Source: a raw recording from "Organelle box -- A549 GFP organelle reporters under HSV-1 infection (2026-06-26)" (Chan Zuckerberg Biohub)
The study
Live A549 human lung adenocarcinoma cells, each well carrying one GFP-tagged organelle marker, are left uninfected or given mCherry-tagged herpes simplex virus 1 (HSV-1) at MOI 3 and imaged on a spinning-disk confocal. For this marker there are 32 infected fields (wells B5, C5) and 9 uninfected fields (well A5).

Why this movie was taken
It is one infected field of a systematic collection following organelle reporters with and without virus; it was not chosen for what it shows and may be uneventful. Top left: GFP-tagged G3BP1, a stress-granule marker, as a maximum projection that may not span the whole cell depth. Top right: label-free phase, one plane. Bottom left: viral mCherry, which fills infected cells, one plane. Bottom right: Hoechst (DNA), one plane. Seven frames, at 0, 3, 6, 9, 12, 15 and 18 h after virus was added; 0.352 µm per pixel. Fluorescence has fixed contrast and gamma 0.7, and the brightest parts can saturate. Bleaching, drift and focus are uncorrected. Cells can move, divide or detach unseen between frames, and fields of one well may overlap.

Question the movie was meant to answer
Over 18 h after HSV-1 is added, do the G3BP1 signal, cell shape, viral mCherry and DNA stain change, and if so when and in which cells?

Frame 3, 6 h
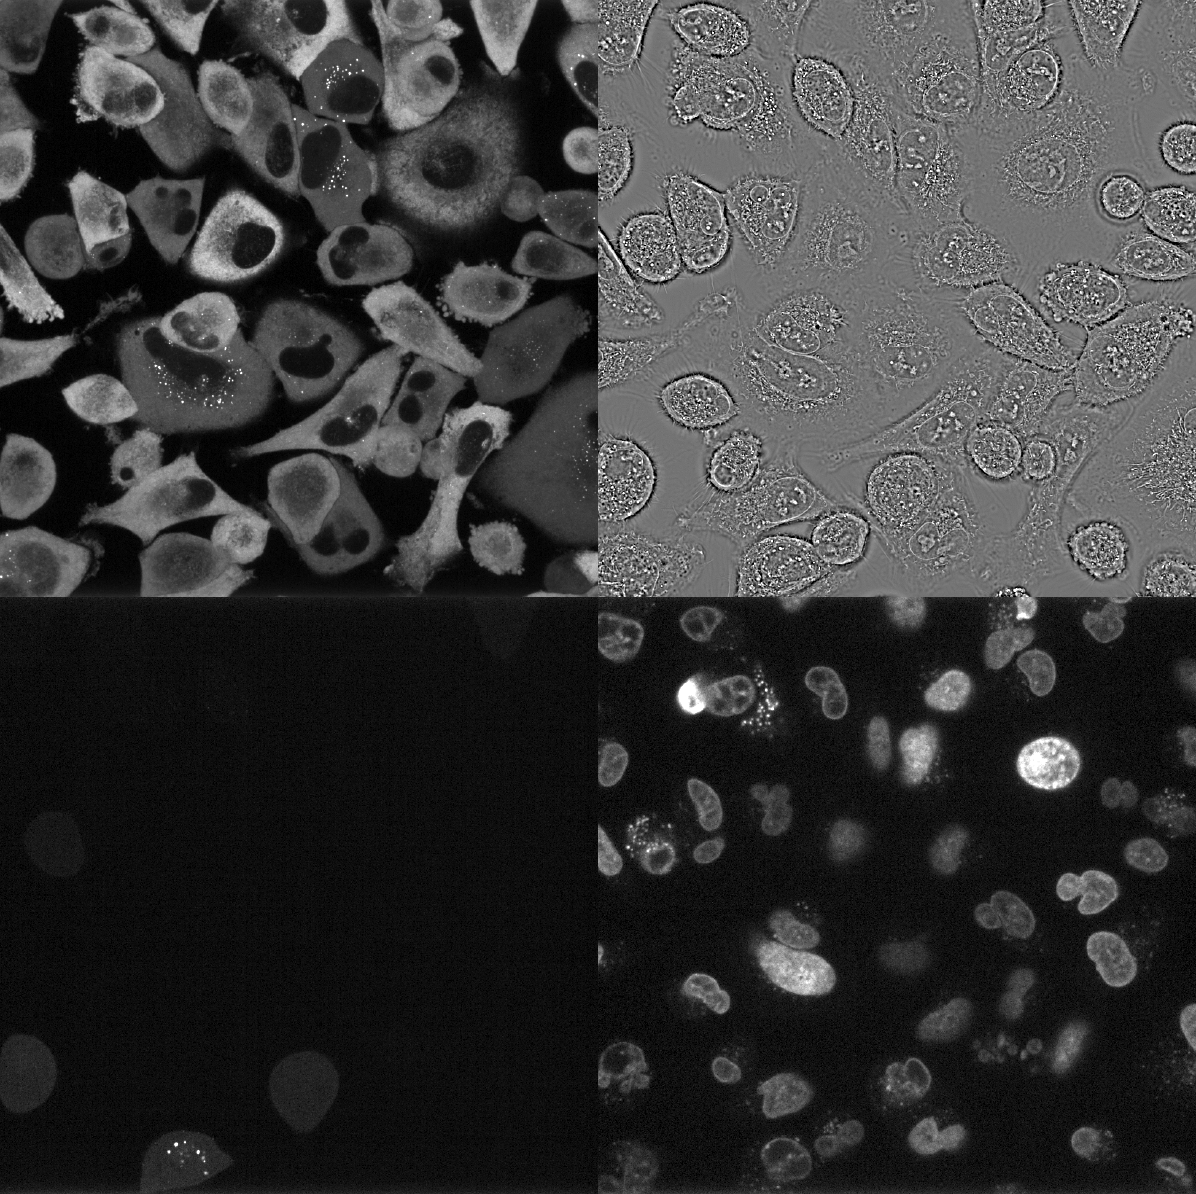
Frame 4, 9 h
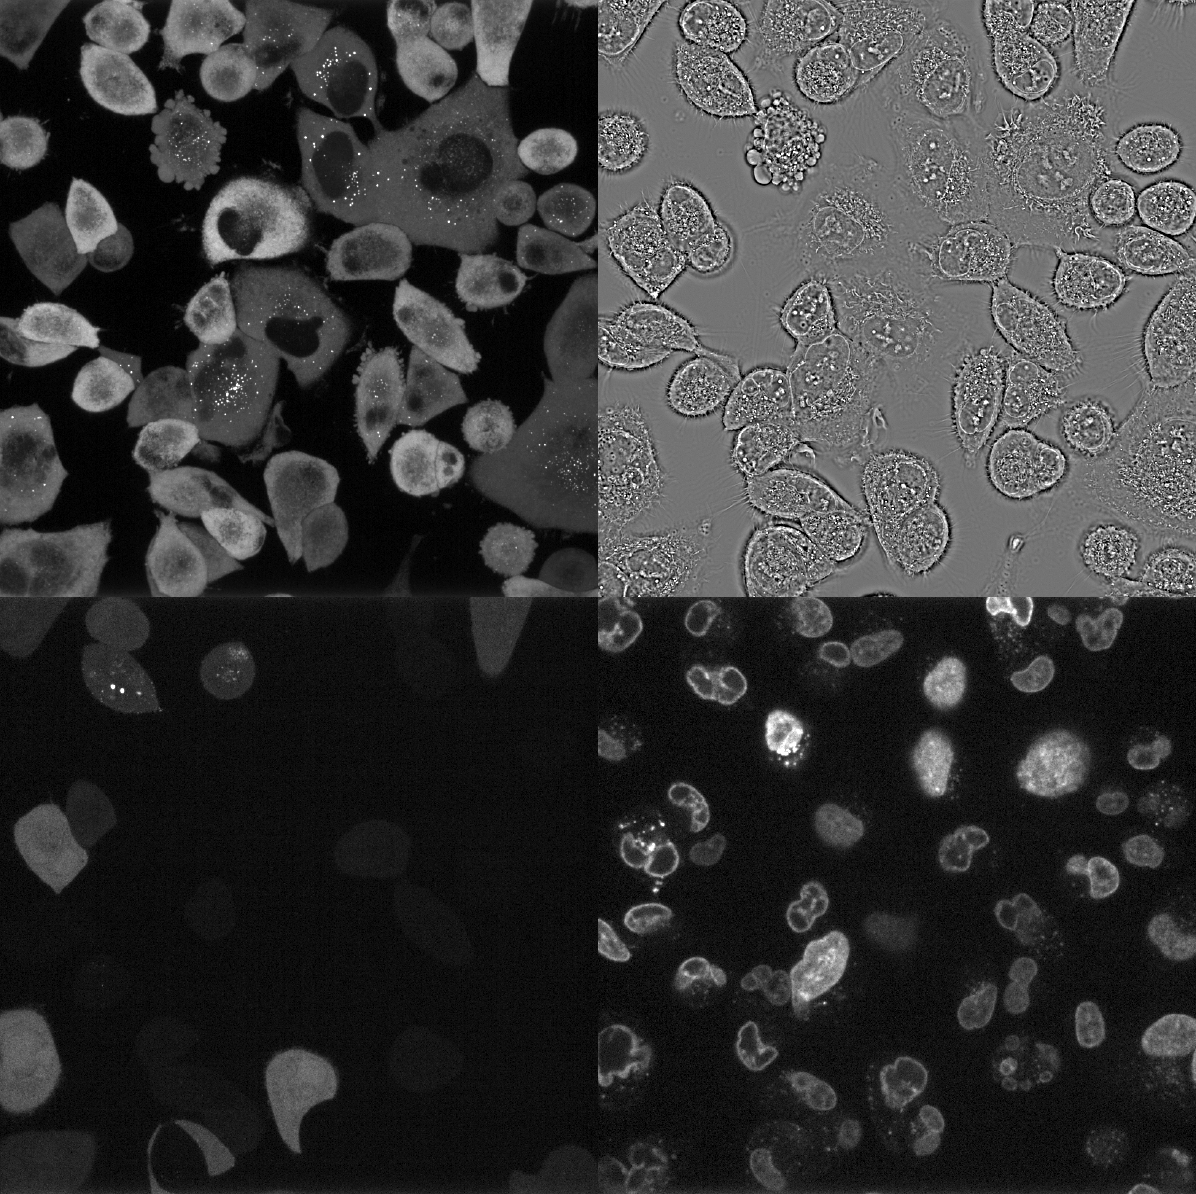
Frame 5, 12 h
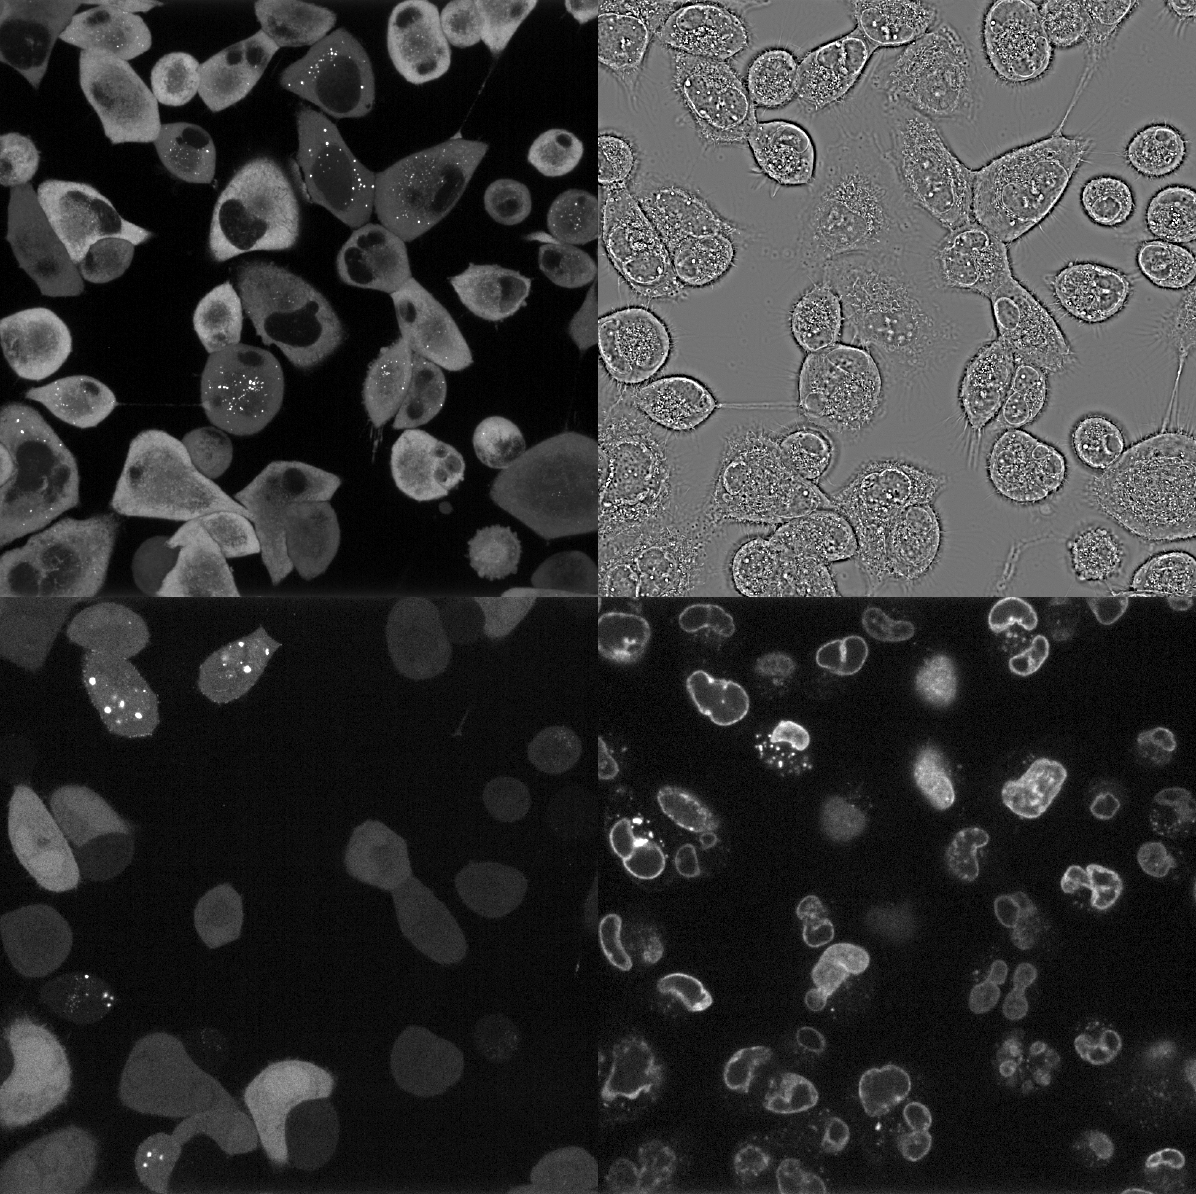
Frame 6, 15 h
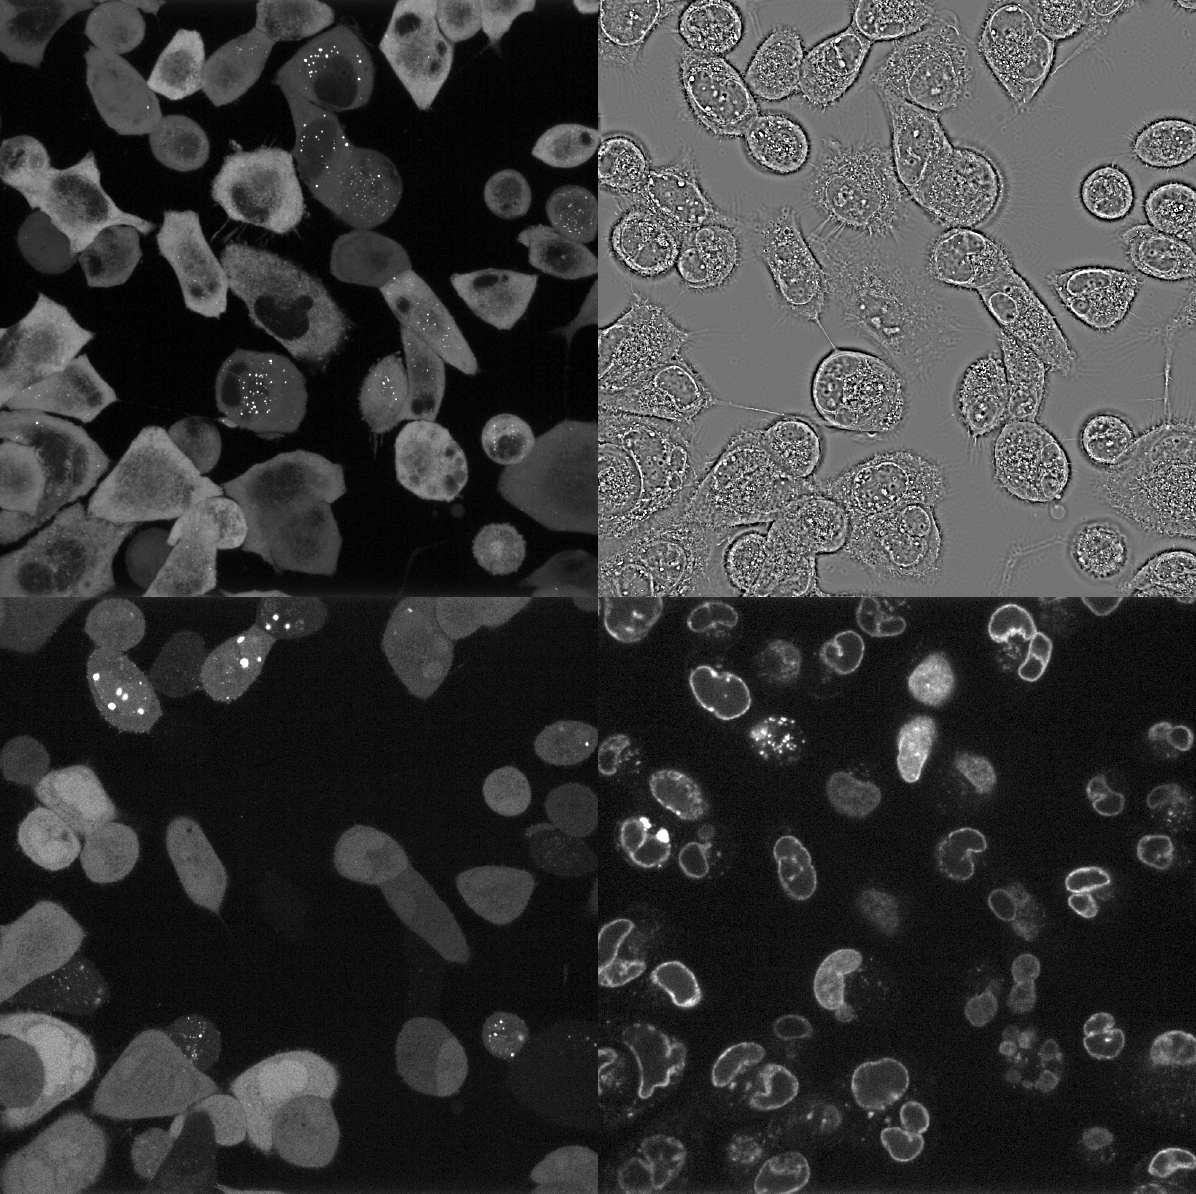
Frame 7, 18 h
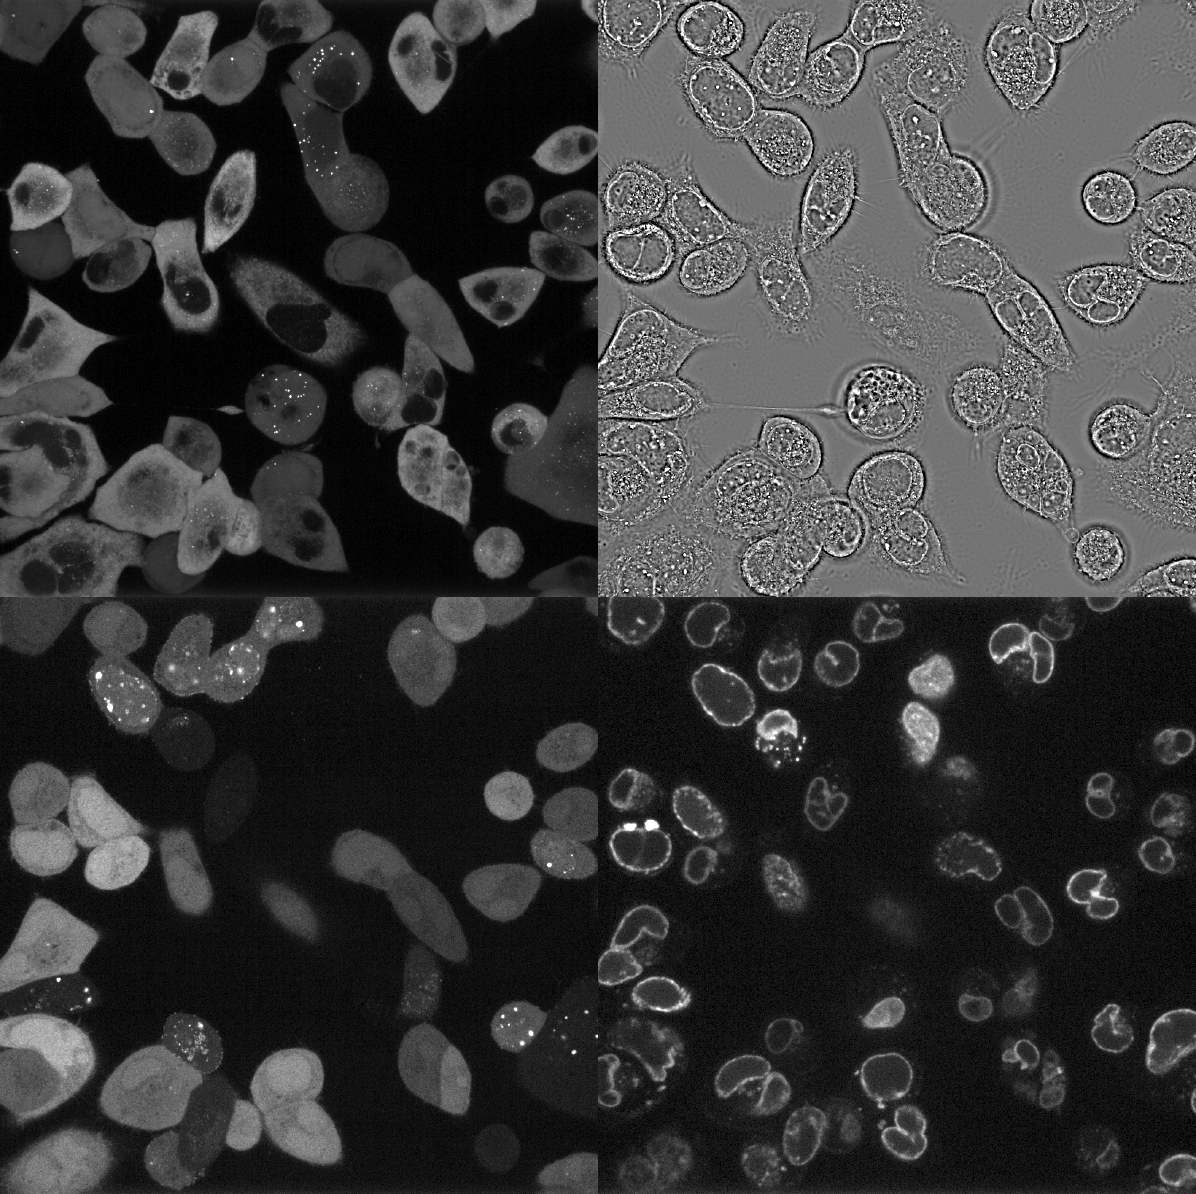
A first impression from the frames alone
G3BP1 condenses mainly in dim, mCherry-negative cells and not in cells expressing viral mCherry. Frames: from 6-9 h many bright G3BP1 puncta lie in large, dim cells without mCherry and without chromatin rims, while most mCherry-positive cells stay smooth. Knowledge: G3BP1 condensation is favoured by higher concentration, so an overexpression artifact should favour bright cells; HSV-1 ICP34.5, Us11 and vhs counter PKR-driven granules. Inference: the punctate cells may be stalled or abortive infections, bystanders stressed by infected neighbours, or cells with RNase L-dependent bodies instead of canonical stress granules. A few exceptions show that the split is not absolute, and thin, dim cells make puncta easier to see.

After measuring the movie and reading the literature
Stress-granule cells are slow to show herpesvirus reporter
In lung cells exposed to herpesvirus, small dots of the stress protein G3BP1 appear mostly in cells not showing the virus's red marker, and among cells still unmarked at 9 hours, those with dots were less often clearly red by 18 hours (8 of 17) than those without (76 of 92).

What cannot be tested here comes first: no viral early protein, translation, phospho-eIF2alpha or second granule marker was filmed, so infection of mCherry-negative cells and the cause of their granules are inferred. One test that could be run, delay among cells with the lowest mCherry at 9 h, was not significant (6/13 vs 33/47).

The granules are real. Bright round G3BP1 dots appear from 6-9 h, in a few cells from 3 h. No control cell in two uninfected fields of one well reached four dots (0/437 cell-frames, 0/124 among the dimmer ones), while all four infected fields had such cells.

The main contrast holds. At 15 h, 18/50 mCherry-negative cells were punctate against 8/201 positive; at 18 h, 9/26 against 7/236. It survives matching for brightness, area, movie and frame. It is not universal: field C_5_10 shows the reverse, and 11/70 punctate tracks were first punctate when already positive.

The dim and large part is weaker. Spots of fixed strength are much easier to find in dim cells, though no harder in mCherry-positive ones. Later-punctate cells were not clearly dimmer at 3 h, and small, rounded cells also have granules.

The split is partly a sequence. Of cells negative at 9 h and followed to 18 h, 8/17 with granules became clearly positive against 76/92 without (P=0.003), in the same direction in all four movies, but with 3-6 punctate cells each. Of 11 tracks that converted, 9 were below threshold just before onset; yet 11/20 non-converters also lost granules, so fading is not tied to reporter onset. Punctate cells have brighter Hoechst, and the delay is significant only in Hoechst-dim cells, so cell state or dye may contribute.

Image handling: GFP is a maximum projection and mCherry a single plane, so mCherry in a flat cell could be under-sampled; negative cells sit at control background (about 14), and spread positive cells are visible. Projection can hide or stack puncta but would not make them absent from controls. Gamma was undone before measuring; saturation is rare. Frames 3 h apart can miss brief granules, and links were lost for 10/27 and 98/190 cells.

No paper accompanies the data. The nearest result opened is Sindbis imaging in which granules precede an mCherry reporter and sometimes no infection follows. Sendai work and HSV-1 granules in HT1080 cells are close. What remains new is the per-cell relation in HSV-1, in two infected wells and one control well.

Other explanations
1. Bystander (paracrine) granules in uninfected cells. For: known for calicivirus (PMC8976915); 5/17 stay negative. Against: MOI 3, and 8/17 become positive, though secondary infection would look the same and would also produce the delay. About 0.17, higher for the persistent minority.
2. RNase L bodies rather than stress granules: small, round, in A549 (PMC7008361). Resolution here cannot decide; compatible with the best explanation, about even.
3. Detection bias in dim, thin cells: explains part of the dimness, not the mCherry split. About 0.05 for the split.
4. Cell state, ploidy or Hoechst load sets both. For: punctate cells have brighter Hoechst (220 vs 145 at 18 h; 389 vs 230 at 3 h), and Hoechst-dim cells convert more (30% vs 15%); the delay is not significant in Hoechst-bright cells alone. Against: it holds in Hoechst-dim cells (4/8 vs 56/65, P=0.03); one plane only. About 0.17.
5. Punctate cells are simply at an earlier stage (lower mCherry at 9 h), with puncta a stage mark and no added delay. Partly supported by the R<=16 result; not separable from the best explanation with 13 cells.
6. G3BP1 overexpression artefact: puncta need the infected wells, but bright cells cannot be fully cleared and overexpression may lower the threshold. About 0.06.

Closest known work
Nearest: PMC6548403 (opened passages): live imaging of Sindbis virus with mCherry-nsP3 and GFP-TIA-1 or ZAP-GFP. Granules precede the reporter, can be transient, and some punctate cells never become positive (TIA-1: 15/19 did). Same logic; RNA virus, other markers and cells.
PMC10695362 (opened passages): granule-positive cells in Sendai/RSV infection have low viral protein or reporter because translation is inhibited. Different viruses and trigger.
PMC13431489 (opened passages): HT1080 GFP-G3BP1 with HSV-1 MOI 1; granules need live virus, STING and PERK, with reduced translation; scored as percent of cells at 24-36 h, no per-cell viral reporter in the passages read.
PMC6070287 (opened passages): HSV translation shutoff at the earliest stage, then recovery; no granule result in passages read.
PMC6570482 (opened passages): antiviral signalling in rare abortively HSV-1-infected cells; no granules in passages read.
PMC8976915 (opened passages): bystander granules, calicivirus. PMC7008361 (opened passages): RNase L bodies after dsRNA.
PMC6052315: tried, not in the open collection, unread.
Left as new: the per-cell relation between G3BP1 puncta and a reporter in live HSV-1 infection.

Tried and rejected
Two loose spot detectors (they scored texture in controls). A purely visual origin of the mCherry split (spot implantation, matching). Pre-existing dimness at 3 h. My earlier wording that granules usually dissolve as the virus takes over was narrowed, because non-converters also lose them (11/20). The 0 h baseline comparison is not used because at least one 0-3 h link was wrong (track 31). In 0 h to 18 h linking, 10/27 punctate and 98/190 non-punctate cells were lost between 9 and 18 h. The folder other8, already in the sandbox, was not one of the five movies opened and was not used.

